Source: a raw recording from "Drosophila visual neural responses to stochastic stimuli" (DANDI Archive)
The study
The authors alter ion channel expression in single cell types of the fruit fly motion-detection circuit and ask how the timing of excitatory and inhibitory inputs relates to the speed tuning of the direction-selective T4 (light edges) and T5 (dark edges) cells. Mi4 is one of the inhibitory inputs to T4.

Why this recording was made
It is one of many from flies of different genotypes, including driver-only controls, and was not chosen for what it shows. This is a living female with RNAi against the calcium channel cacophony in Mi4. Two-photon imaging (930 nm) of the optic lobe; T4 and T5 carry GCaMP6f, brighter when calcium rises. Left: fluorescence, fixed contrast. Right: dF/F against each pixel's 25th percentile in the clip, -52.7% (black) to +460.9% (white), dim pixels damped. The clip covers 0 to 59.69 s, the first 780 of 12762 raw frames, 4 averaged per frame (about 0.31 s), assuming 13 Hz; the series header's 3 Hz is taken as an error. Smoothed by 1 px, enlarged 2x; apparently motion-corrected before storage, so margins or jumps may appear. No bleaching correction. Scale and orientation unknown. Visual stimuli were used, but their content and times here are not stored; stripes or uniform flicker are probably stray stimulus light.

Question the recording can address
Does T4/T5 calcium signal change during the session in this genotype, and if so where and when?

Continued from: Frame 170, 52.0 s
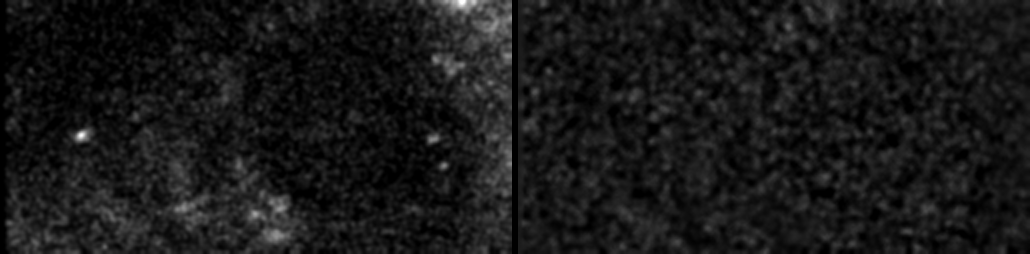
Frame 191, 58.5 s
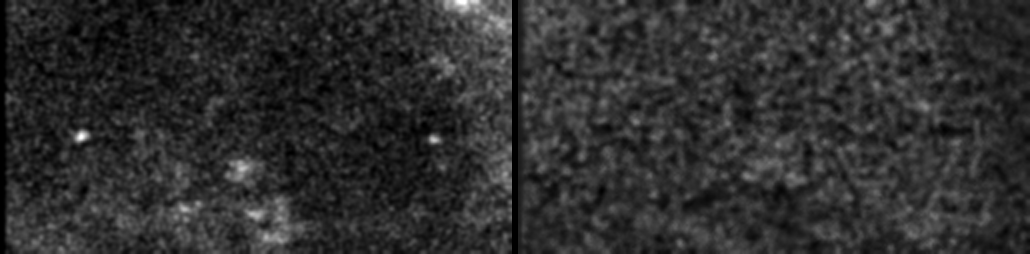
The T4/T5 population stays at rest for about five seconds, with no dF/F cluster standing clear of the grain through 57.2 s. The neuropil cluster keeps its faint lobes and both compact spots hold position, so the quiet reflects cells without effective drive rather than a lost plane. The whole-field light is low and steady all this time.

The light starts to rise at about 57.2 s, and a small group of processes beside the cluster, on the side of the dim tissue, responds almost at once. It gains from 57.5 s and by 58.5 s is more than twice its resting signal above the background, with a weak dF/F patch. This is the same site that responded at 9.5 s, again at the very start of a rise in light. Repetition at one place, at the same phase, favours calcium entry into visually driven T4/T5 terminals or dendrites over a chance shift in focus. The compact spots are unchanged, although a small process beside one of them flickers.

The grain rises almost everywhere but least over the bright neuropil band and compact spots, as added stray light predicts. Neither the long rest nor this local gain indicates sustained T4 disinhibition.

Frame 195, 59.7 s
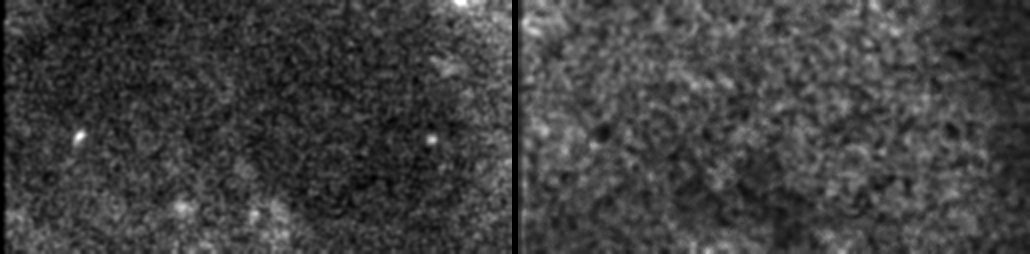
The T4/T5 population ends the clip with activity passing between two small sites. The processes beside the neuropil cluster that gained signal at 58.5 s shrink by 58.8 s and are nearly at rest by 59.1 s, as expected when calcium is cleared after brief drive. Meanwhile processes at the margin of this neuropil gain steadily and reach well over twice their resting signal by 59.7 s. The same two sites were active in the same order at 9–12 s, again during a rise in light, so this looks like a repeated visual response rather than movement. The compact spot beside the neuropil band flickers without a lasting change.

The grain keeps rising almost everywhere and forms no other coherent cluster, while the band, compact spots and neuropil cluster stay dark in dF/F. That again favours added light, probably from a stimulus, over population-wide calcium entry.

Over this minute, T4/T5 calcium rose in brief, local episodes confined to periods when the whole-field light was rising or falling, and was at rest under steady dark or steady bright light. This points to visual drive. Without known stimuli or separation of T4 from T5, the episodes cannot be attributed to Mi4 knockdown.

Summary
T4 and T5 detect moving light and dark edges by comparing offset inputs. In T4, these include excitation from Mi1 and Tm3 and delayed inhibition from Mi4. Here RNAi targets cacophony in Mi4, which probably weakens or retimes its GABA release.

The labelled neuropil rested under steady dark (0–8, 28–33, 52–57 s) and steady bright light (about 16–21, 40–45 s). Local signals appeared when the whole-field light, probably stray stimulus light, rose (8–13, 33–38 s, from 57 s) or fell (21–27, 45.5–51 s). The strongest came at 12.6, 24.0, 34.5–35.1 and 47.1 s in tissue dim at rest. The neuropil cluster was active at 21.5–25.5, 34.5–39.7 and 48.6–49.5 s, and a site beside it at 9.5, 25.2, 46.2 and 58.5 s. The band and both compact spots showed no convincing response.

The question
Yes. T4/T5 calcium very probably changes, locally and transiently, at the times above. About 88% of local activity falls in the 47% of the clip when the light is changing. Focus is an unlikely general cause: the compact spots keep their place and brightness, and the neuropil cluster varies independently of them and of its neighbouring patch. Four other flies, including Mi4 and Mi1 driver-only controls, show brief local signals in the same five periods, so this timing is shared by the stimulus protocol and not specific to this genotype. Stimulus content and T4/T5 separation are missing, and fields and contrast differ between flies, so the clip says nothing firm about Mi4 knockdown beyond the absence of sustained activity.

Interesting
1. The cells answer changes in light and ignore steady levels. Rises begin about 8.3, 33.2 and 57.2 s, and each is followed by local responses. Moving edges are the likely drive; confidence is high that responses are stimulus-locked, moderate that edges cause them. Test: align the full series with the stimulus log.

2. The order of recruitment reverses between light cycles. In the first, sites lead toward the neuropil patches (11.7–12.6 s and mostly at 23.7–25.2 s); in the second, away from them (33.8–35.4 and 46.2–47.7 s). The light also changes mainly early in each ramp of the first cycle and late in those of the second. Edges moving in opposite directions would explain both; moderate confidence. Test: known edge directions with volumetric imaging.

3. One site responds almost equally to rising (34.5–35.1 s) and falling light (47.1 s), yet hardly at all in the first cycle. T4 and T5 terminals sharing a preferred direction and a lobula plate layer (PMC7069908) could do this; low to moderate confidence, since the layer is unidentified and edge position may also differ. Test: T4-only and T5-only labelling.

